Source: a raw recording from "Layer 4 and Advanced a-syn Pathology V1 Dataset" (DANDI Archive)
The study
Alpha-synuclein preformed fibrils, which seed Lewy-like aggregates, were injected into mouse primary visual cortex (V1), and neuronal calcium was imaged there in vivo, in layer 4 at 3-6 months after injection and, in another mouse line, at 11-13 months.

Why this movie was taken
It is one of many recordings collected to follow V1 activity during pathology; it was not chosen for what it shows. Live Scnn1a-Cre:GCaMP8s mouse 1149, 6 months after injection; the file does not say whether it got fibrils or was a control. Two-photon imaging of GCaMP8s, mainly in layer 4 excitatory neurons; it brightens when they fire and does not label aggregates. The run is labelled DG, read as drifting gratings; stimulus times are not stored. Left: fluorescence, fixed contrast. Right: dF/F of the same field against each pixel's 30th percentile in this clip, black 0% to white +94%; fine speckle is noise, embossed edges are tissue motion. Excerpt of raw frames 483-1082 of 1500, recorded at 10 Hz, 4 averaged per frame: 150 frames, 0.4 s apart, 0 to 59.6 s. Brief events are blurred by averaging. Rigidly aligned and smoothed; bleaching uncorrected. Scale not recorded; orientation may be rotated or mirrored.

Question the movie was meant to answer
Which cells in the field change in calcium signal during the visual stimulation run, when, and are any changes shared between cells?

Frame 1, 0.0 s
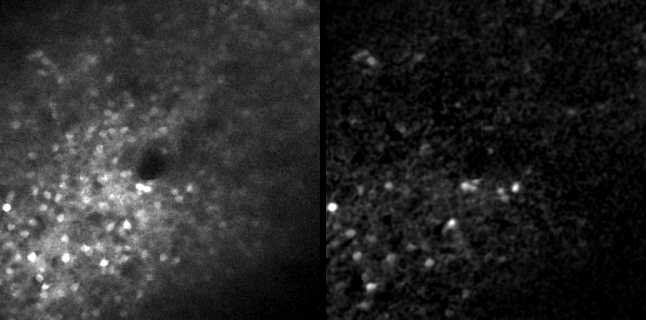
Layer 4 excitatory neurons of primary visual cortex are the main recipients of visual thalamic input, which they combine with recurrent excitation and local inhibition before passing it on, largely to layer 2/3. In mouse V1, drifting gratings typically drive only neurons tuned to the current orientation and direction, so active subsets should change with the stimulus. Spikes open voltage-gated calcium channels, and GCaMP8s reports the calcium entry as a rapid brightening that outlasts the spikes. The run probes which neurons respond and whether they do so together. Alpha-synuclein aggregates could disturb this by impairing synapses, but this animal's treatment is unknown and aggregates are unlabelled.

Labelled somata crowd one side of the field and thin out away from it, probably through uneven expression or a tilted imaging plane. They surround a dark, unlabelled gap, likely a blood vessel. Activity is already sparse and distributed: roughly a dozen or more somata stand above their own baselines, strongest in one at the field's edge, with others beside the vessel and scattered through the dense population. Many equally visible neighbours stay near baseline, so resting brightness alone does not mark firing. One frame cannot separate a shared grating response from coincident spontaneous firing.

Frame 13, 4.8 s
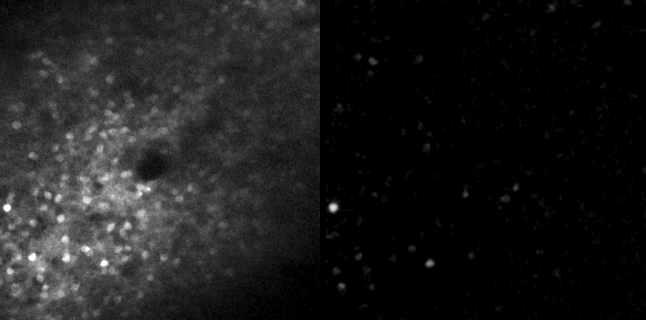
The active ensemble is winding down cell by cell, while a weaker signal shared across the tissue rises and falls twice. The soma in the dense population below the vessel halves within about 1.6 s, the cells beside the vessel decline over roughly 3 s, and the small group far from the dense population holds until about 4 s. Another lower soma strengthens only at 2.8 s and a few more brighten after 1.6 s, so membership shifts rather than one synchronous burst simply decaying. GCaMP8s clears within about a second after brief firing, so the edge cell and one lower soma, still raised at 4.8 s, are probably still spiking; altered calcium handling is less likely but not excluded.

Between cells, the diffuse signal peaks at about 15% above baseline at 0.8 s, dips below baseline at 2.0 s, returns to the same height at 2.8 s and is below baseline field-wide by 4.8 s. This probably reflects two waves of pooled dendritic and axonal activity, as with stimulus or arousal changes, although a slight focal shift could contribute. Without stimulus times, grating onset and offset remain guesses.

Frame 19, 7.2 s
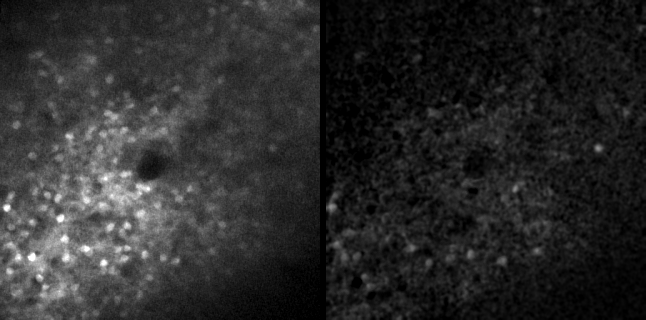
The local network passes through a quiet spell and then recruits again. The edge cell and the lower soma fade gradually from 4.8 to 6.4 s, as expected if their firing is tapering off, while the tissue between cells sinks to about 10% below baseline at 5.6 s. The diffuse signal then returns, first on the sparsely labelled side at 6.4-6.8 s and across the dense population by 7.2 s. The unlabelled corner of the field does not follow the rise, which argues for calcium in dendrites and axons rather than stray light from the screen, although a focal shift is not excluded.

Individual neurons join within this shared rise: an isolated soma on the sparse side from 6.8 s, then a loose row below the vessel by 7.2 s. A few somata stay darker than their surroundings, so recruitment is selective. Renewed visual drive or arousal could explain this. The side-to-side delay may reflect differing baselines, not a travelling wave, and so few, unevenly spaced rises cannot establish a stimulus rhythm.

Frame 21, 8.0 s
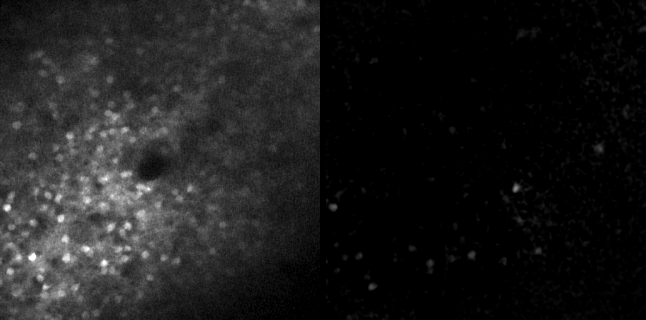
The shared activity collapses while a handful of neurons stay raised, so somatic firing and the tissue-wide signal come apart. At 7.6 s the diffuse signal has fallen to about two-thirds of its 7.2 s level, by a similar fraction in the dense population, beside the vessel and on the sparse side. It then drops to baseline or below across nearly all of the field by 8.0 s, leaving only faint remnants toward the sparse side. This shared rise therefore lasted little more than a second, short enough for a brief burst of input to dendrites and axons. The fine arrangement of cells stays unchanged through the fall, so calcium clearing is likelier than a focal shift, though a small one cannot be excluded.

The soma on the sparse side of the vessel strengthens by 7.6 s and remains raised at 8.0 s, as does a cell at the field's edge. The row below the vessel declines unevenly, and the isolated sparse-side soma fades. The persistent cells are probably still spiking or clearing calcium from a recent burst; their signal is not simply background haze.

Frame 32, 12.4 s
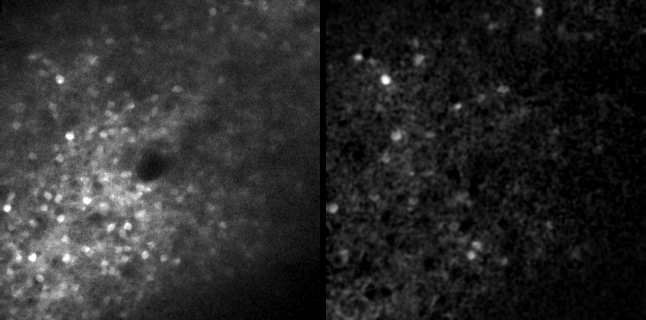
A new set of neurons takes over as shared activity falls and returns, so the active ensemble turns over rather than the same cells repeating. About a dozen somata rise together as tissue-wide signal returns by 8.8 s, more than scattered independent onsets would give, so this recruitment is partly shared. The diffuse signal fades by 9.6 s, stays low through 10.8 s, climbs by 11.2 s and is strongest in the dense population at 12.4 s. These rises are irregularly spaced, which weakens the case for a simple stimulus rhythm and leaves arousal or spontaneous network events as alternatives.

The clearest recruit, a soma beyond the dense population, is faint at 10.4 s, jumps by 10.8 s while the neuropil is quiet, and stays high through 12.4 s. It is probably spiking repeatedly, on drive not shared by its neighbours. A distant soma at the field's edge jumps by 11.2 s. One cell of a weak pair at the dense population's margin flickers from 10.0 s, and a nearby soma switches on only by 12.4 s. The cell on the vessel's sparse side dwindles by 11.6 s. Bright-dark edges beside some somata suggest slight tissue movement, so weaker changes are less secure.

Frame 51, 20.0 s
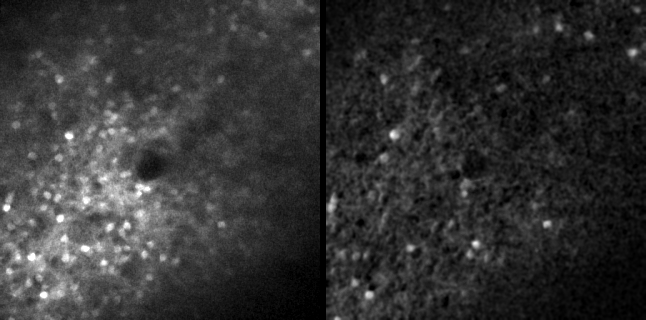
Individual neurons now follow clearly different time courses, from bursts of a few seconds to activity lasting the whole interval. The soma on the upper margin of the dense population intensifies by 13.6 s, dips to about half at 17.2 s and is strong again at 20.0 s, far longer than GCaMP8s decay after a brief burst, so it probably keeps spiking. A cell in the lower population and another above the vessel are strong at 13.6-14.8 s, weaken by 16.0 s and are largely gone by 17.6 s. The earlier leading recruit beyond the dense population has dimmed by almost half at 13.6 s and is weak by 15.2 s. A low soma joins by 14.8 s and persists, as does one on the far sparse side with a lull near 16.8 s; neighbours of the latter are active at 20.0 s. These staggered onsets suggest individual drive rather than one common event.

The diffuse signal is raised at 14.8, 17.6 and 19.2-20.0 s and low between them. Embossed texture and stretched somata at 17.6 and 20.0 s now strengthen the tissue-movement alternative, perhaps movement of the animal with or without arousal-related neuropil activity.

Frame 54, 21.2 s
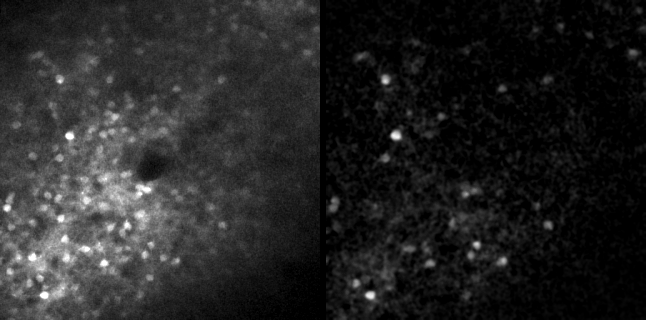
The shared signal falls to about a third within 1.2 s while selected neurons stay active, again separating somatic firing from the tissue-wide signal. By 21.2 s the tissue is only slightly above baseline over most of the sparse side, with a somewhat stronger haze in the dense population below the vessel. The embossed texture clears by 20.4 s, as expected when a small sideways movement ends. The vessel keeps its size and the fine arrangement of cells is unchanged, so a shift in depth is not evident and most of the drop probably reflects less calcium in dendrites and axons.

The upper-margin soma stays strong and the low soma ends stronger, consistent with continued spiking. The far sparse-side group fades, and a neighbouring pair in the lower population weakens modestly from 20.8 s. A soma above the dense population strengthens as two lower cells emerge at 20.8 s and remain at 21.2 s. Their near-coincident onset could reflect common drive, and it comes while the diffuse signal is falling, so they do not simply follow the haze.

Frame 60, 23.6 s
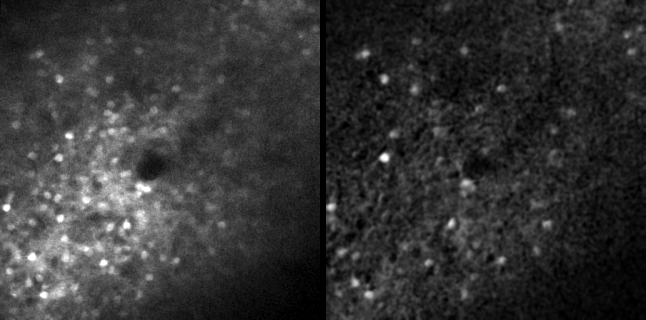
Activity shifts between nearby neurons, showing that layer 4 cells two to three soma widths apart can be driven differently. The long-active upper-margin soma weakens after 21.6 s, while a nearby cell, moderately raised before, climbs steeply between 22.0 and 22.4 s and stays high through 23.6 s. Opposite changes this close together are hard to explain by a common focal shift. The exchange is not private to the pair: the isolated soma above the dense population also peaks at 22.0-22.4 s, rivalling the climbing cell. Different tuning to a changed grating would fit, as would local competition through inhibition, but neither is shown.

Elsewhere, an edge cell and one in the lower population strengthen by 22.4 s, near the nearby cell's rise, so some drive may be shared. The low soma and the two late-appearing lower cells wane. A cluster beside the vessel brightens from 22.4 s with a faint thread along the rim, perhaps a dendrite or a motion edge.

The tissue-wide signal bottoms out at 21.6 s and recovers unevenly to nearly 20% above baseline at 23.6 s, among the strongest shared rises so far. Embossing returns with it, so movement may contribute.

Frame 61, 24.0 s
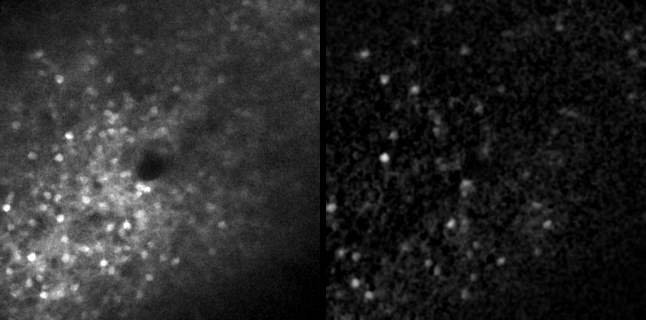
The tissue-wide signal halves within one 0.4 s step while most of the active neurons stay raised, so somatic firing and the shared signal again come apart. Between cells, dendrites and axons fall from about 20% to 9% above baseline, by a similar amount in the dense population, beside the vessel and on the sparse side, so activity is reduced but not yet gone. GCaMP8s clears fast enough for such a fall once input stops. The embossed texture softens in the same step, so the end of a small tissue movement may contribute, but the fine arrangement of cells is otherwise unchanged.

The neuron that took over from the upper-margin cell remains the strongest but dims by about a fifth, as does the cell below the vessel, and the vessel-side cluster falls further. This shared dimming could largely be loss of the overlying haze. The far sparse-side cells fade more, while a small soma in the lower population becomes slightly clearer, too weakly to call new firing.

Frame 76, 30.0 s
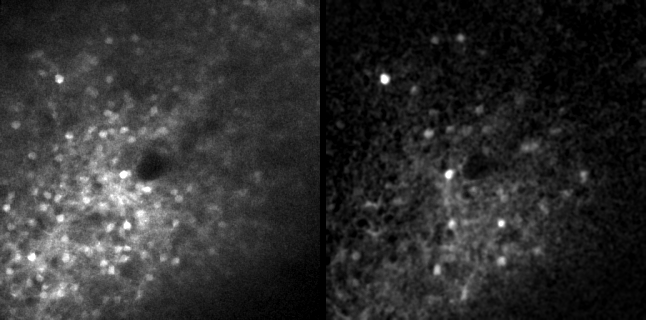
The network settles into a weaker state and then recruits sharply, mixing newly active neurons with cells that had been active before. The neuron that took over from the upper-margin cell holds at about half its peak until 26.0 s and then fades through 28.8 s, more slowly than GCaMP8s decays, so its firing probably tapers rather than stops at once. The isolated soma above the dense population fires briefly at 25.6 s while the tissue is barely active. A far soma beyond the dense population emerges by 27.2 s and persists to 28.8 s.

By 30.0 s, a soma at the vessel's edge is strongly raised after only a faint rise at 27.2-27.6 s, and one below the vessel toward the sparse side newly stands out. The isolated soma, nearly silent at 28.8 s, is now the strongest, in another of its repeated bursts. A dozen or so somata rise between 29.2 and 30.0 s, more than independent timing would give, so their drive is partly shared, visual or arousal-related.

Neuropil signal dips below baseline at 25.2 s, returns modestly at 26.0 and 27.6 s, drops by 28.8 s and is strongest below the vessel at 30.0 s. A streak beneath the vessel-edge soma may be its dendrite, but curved edges elsewhere suggest that tissue movement contributes.

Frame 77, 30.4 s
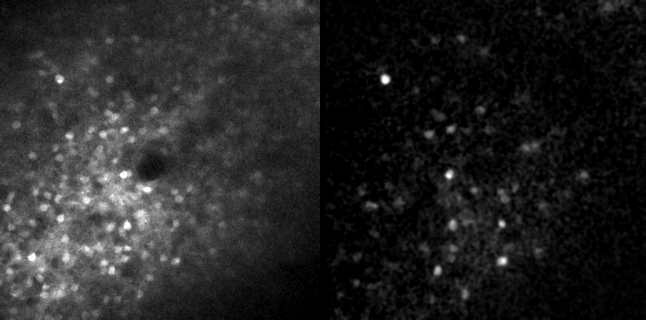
The shared signal falls by more than half within one 0.4 s step while most of the recruited neurons stay raised, repeating the split between somatic firing and pooled dendritic and axonal activity. Between cells, GCaMP8s signal drops most in the dense population, from about 18% to 6% above baseline, and stays highest beside and below the vessel. Curved edges in the dense population give way to compact somata, so settling tissue may add to the fall.

The neurons do not change together: the isolated soma above the dense population stays strong, the vessel-edge cell dims slightly and the one below the vessel toward the sparse side loses about a quarter. A soma deeper on that same side brightens against the falling background, as does a weaker one at the dense population's upper margin. The deeper cell's rise probably reflects further spiking, although refocusing could contribute. The streak beneath the vessel-edge soma nearly vanishes while its soma persists, which weakens the dendrite reading, though thin dendrites can clear calcium faster than somata.

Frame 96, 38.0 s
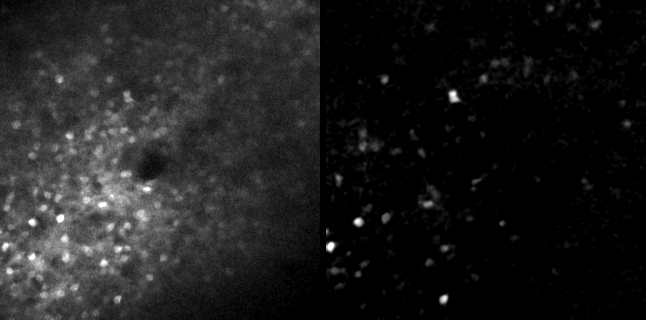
The active ensemble turns over almost completely, and most of the new neurons join within about two seconds. The isolated soma above the dense population halves by 33.6 s, recovers at 34.4 s and is only weakly raised by 38.0 s. The vessel-edge cell is largely gone by about 35.6 s, and the deeper sparse-side cell by 32.8 s. The cell below the vessel toward the sparse side fires in repeated bouts, at 32.8 s and again at 35.2-36.4 s, and is weak by 38.0 s.

An edge cell switches on alone by 32.8 s. A low soma follows by 34.0-34.4 s, then a soma above the vessel and a lower-population cell between 34.4 and 35.6 s, with several others; another below the vessel stays modestly raised. The edge, low, above-vessel and lower-population cells remain strong at 38.0 s, so they probably spike repeatedly. The clustered starts suggest partly common drive, perhaps a changed grating or arousal, whereas the edge cell's earlier start favours its own.

Pooled dendritic and axonal signal is widespread at 31.6-32.4 s, then collapses below baseline at 33.2-33.6 s as several somata stay raised. It returns as the new cells join, is concentrated in the dense population by 35.6 s and sinks to near or below baseline by 38.0 s. Streaky texture suggests tissue movement contributes.

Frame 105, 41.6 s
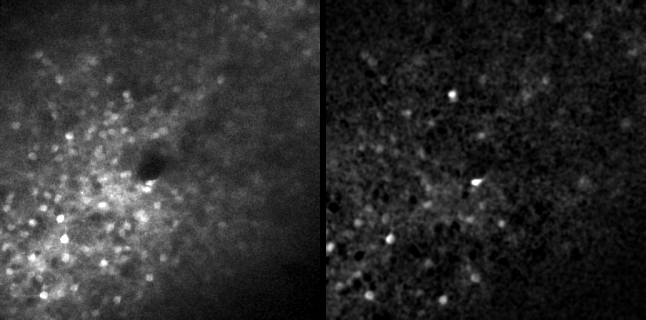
The ensemble hands over again, with the earlier neurons winding down at different rates as new ones join. The soma above the vessel falls by about a third but stays clearly raised, so it probably keeps spiking at a lower rate. The edge cell is still strong at 39.2 s and then tapers, while the low soma and the lower-population cell also weaken. That cell's neighbour peaks near 39.2 s and fades by 40.4 s, a shorter burst.

A soma on the vessel's lower rim, active briefly at 38.8 s, climbs from 40.0 s to become one of the strongest by 41.6 s, while the cell just beneath it rises until 40.8 s and then fades. Their divergence suggests partly separate drive, although displacement along the vessel wall could contribute. Two lower somata rise steeply only between 40.8 and 41.6 s, too sharply for slow drift.

Pooled dendritic and axonal signal rises slightly at 39.2 s, falls below baseline by 40.0 s and rebuilds through 41.6 s. The late recruits therefore coincide with a shared rise, consistent with partly common visual or arousal drive. Several somata stay dark within it, so recruitment remains selective.

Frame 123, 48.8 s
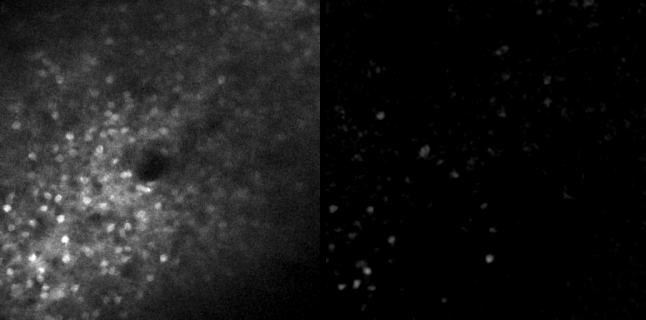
Activity passes from scattered single cells to a clustered group low in the dense population, as the shared signal reaches its strongest rise of the movie so far and then collapses. The soma on the vessel's lower rim stays strong to 42.8 s and has lost about 40% by 44.0 s. The soma above the vessel declines more slowly and is nearly gone by 46.4 s. A dense-population neuron jumps between 42.8 and 43.6 s, then fades, while a lower neighbour outlasts it, tapering through 47.6 s. This again suggests separate drive.

One low neuron is strong from 43.2 s; several neighbours join at 45.6 s within a local haze that peaks at 47.2 s, consistent with shared input to overlapping dendrites and axons. The edge cell that led the movie's opening, quiet for over ten seconds, switches back on within one 0.4 s step at 45.6 s. Another lower cell, below the vessel, builds over 45.6-47.2 s. Spaced cells from the vessel to the sparse side rise together at 42.4-43.2 s and more weakly at 46.0 s, probably through common drive, although movement is not excluded.

Pooled dendritic and axonal signal climbs to about 22% above baseline at 47.2 s and is below baseline by 48.8 s, with several somata still weakly raised. The vessel shows no clear change in outline through the fall, so it probably reflects calcium clearing more than a depth shift.

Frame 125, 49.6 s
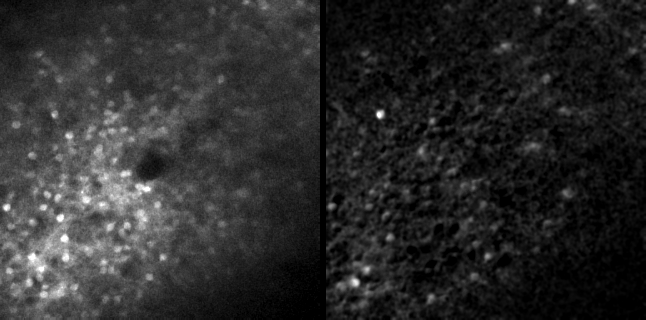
The network recovers from a shared trough, and one neuron among several recruits switches on abruptly. A soma toward the upper side of the dense population, away from the vessel, is only weakly raised through 49.2 s and jumps within the next 0.4 s to become the strongest in the field, with a low-cluster cell close behind. Such an abrupt, compact rise fits a burst of spikes better than the shared recovery alone. About fifteen somata rise over 48.8-49.6 s, more than independent timing would give. In the low cluster, one cell climbs steadily while its neighbour stays raised, but the cell below the vessel toward the sparse side dims, so drive remains selective.

Pooled dendritic and axonal signal returns faintly at 49.2 s, mostly on the sparse side, then spreads across the field by 49.6 s, about 12% above baseline. Several lower somata stay dark within it, probably silent cells outlined by active neuropil. Embossing also returns and the frame shifts sideways, so movement, with or without arousal, probably contributes to some of these rises; a new grating is possible but unshown.

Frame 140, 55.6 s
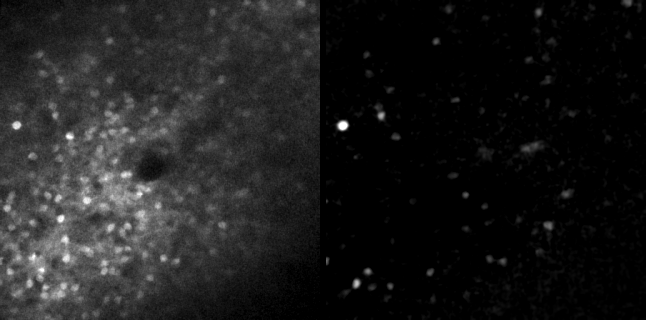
Firing passes from one strongly active neuron to another, while the shared signal fluctuates and then collapses. The soma that jumped at 49.6 s is strongest at 50.0-51.2 s, weakens from 53.2 s and is still about half its peak at 55.6 s, so its firing probably tapers. A soma nearer the field's edge, barely raised at 51.6 s, becomes the strongest by 52.8 s and holds through 55.6 s, too long for one brief spike burst. A change of effective drive, perhaps a new grating, would fit, but stimulus timing is unknown. Two low-cluster neurons stay raised throughout at different levels, and a small soma below the vessel joins from 52.8 s. Several somata beyond the dense population brighten together at 53.6-54.4 s, suggesting some shared drive.

Pooled dendritic and axonal signal peaks at about 18% above baseline at 50.8 s, falls by 51.6 s, rises at 52.8 s, dips, recovers at 54.4 s, then drops slightly below baseline almost everywhere by 55.6 s. The edge neuron barely follows these swings, so its activity is not inherited from the haze. The vessel keeps its outline through the final drop, so a depth shift is not evident and the fall probably reflects calcium clearing.

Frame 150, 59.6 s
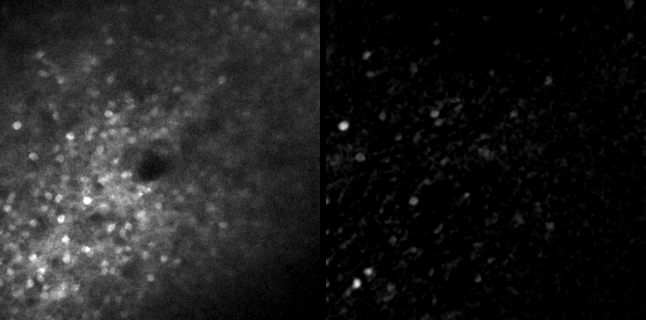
The ensemble turns over once more, with two neurons faintly recruited while the shared signal is still falling. A soma below the vessel, within the dense population, and another toward the edge both rise slightly between 56.4 and 56.8 s. The first dips at 58.0 s and strengthens again by 59.2 s, while the second stays modestly raised. Their near-coincident onset hints at common drive, perhaps visual, but rises this small could coincide by chance. The strong edge neuron dims after 56.4 s but remains raised, so its firing probably tapers.

The edge neuron and the low-cluster pair are weakest at about 57.6-58.0 s, when the tissue is darkest, about 10% below baseline, and the pair roughly doubles as pooled dendritic and axonal signal returns by 58.4 s. Even persistent somata therefore partly follow the shared swings, through common input, overlying neuropil or focus. A soma above the vessel strengthens from 58.4 s within this rise, which fades by 59.6 s as streaky texture points to movement. Across the clip, neurons mostly fire in selective, overlapping bouts, some starting together, over irregular shared fluctuations; without stimulus times, neither can be assigned to gratings, nor to pathology.

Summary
Layer 4 excitatory neurons combine thalamic input, recurrent excitation and local inhibition; GCaMP8s reports the calcium that enters when they spike. Here they fired sparsely, in selective, overlapping bouts, with the brighter cells holding above half-height for about 3 s (median). The group active beside the vessel at 0.0 s faded by about 4 s. A soma beyond the dense population rose at 10.8 s and fired again near 22, 25.6 and 30 s. An upper-margin neuron stayed active from about 13 to 22 s before a nearby cell dominated until about 24 s. Recruitment was sharper at 30.0 s. An edge cell joined by 32.8 s, and a low soma and one above the vessel between 34.0 and 35.6 s, followed by a vessel-rim cell and two lower somata by 41.6 s. A low cluster was active at 45.6-47.6 s, strong neurons began at 49.6 and 52.8 s, and two faint recruits appeared at 56.8 s. Meanwhile, pooled dendritic and axonal signal rose and fell irregularly, often within 0.4-1.2 s, probably mostly network activity with some contribution from tissue movement. It peaked near 23.6 and 47.2 s, about 20% above baseline, and was lowest at about 5.6 and 57.6-58.0 s, about 10% below.

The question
The movie answers this partly. It shows clearly which cells change and when: different somata lead at 0.0, 12.4, 24.0, 41.6 and 59.6 s, while many visible neighbours stay near baseline. Some changes are shared. A dozen or more somata rise together near 8.4, 29.6 and 49.2 s, more than expected from independent timing even with local haze subtracted, and the tissue-wide signal swings across the field. Coherent neuropil with weaker coupling between cells is also known from layer 2/3 of mouse V1 (PMC5519560). Here, active somata often outlast the swings, as at 24.0 and 30.4 s, and correlation between cells is weak on average, so most firing is not simply common signal. The swings have no clear rhythm, and spontaneous runs of the same mouse at 3 months and of another mouse show swings of similar size and bouts of similar length, so neither requires gratings. No change can be tied to gratings without stimulus times, or to pathology without treatment information and aggregate labelling.

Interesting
1. Two neurons a few soma widths apart exchange activity at 21.6-23.6 s. This could mean different orientation tuning, since preferences are largely intermixed in mouse V1 (PMC4974656), or local inhibition. I am fairly sure of the exchange, not its cause; over the whole clip the two cells vary together more than oppositely, which makes steady competition unlikely. Repeated, timed gratings would test tuning; silencing one cell optogenetically would test competition.

2. Tissue-wide signal drops while somata stay raised: to baseline or below at 8.0 s, and by about half in 0.4 s at 24.0 and 30.4 s. Brief pooled input or arousal may ride over longer, cell-specific firing. Confidence is moderate: cell arrangement and vessel outline show no matching change, but small depth shifts could escape notice. Recording running, pupil and several depths, with a calcium-insensitive red marker, would separate movement from activity.

3. The edge neuron that was strongest at 0.0 s is bright in raw fluorescence at 12.4 and 24.0 s, dimmer and dark within the haze at 41.6 s, then switches back on at 45.6 s. It probably paused frequent firing, which had raised its 30th-percentile baseline, so "baseline" need not mean silence. Confidence is moderate, since the abrupt return favours firing over focus. Targeted electrical recording, or the red marker with spike inference, would test it.

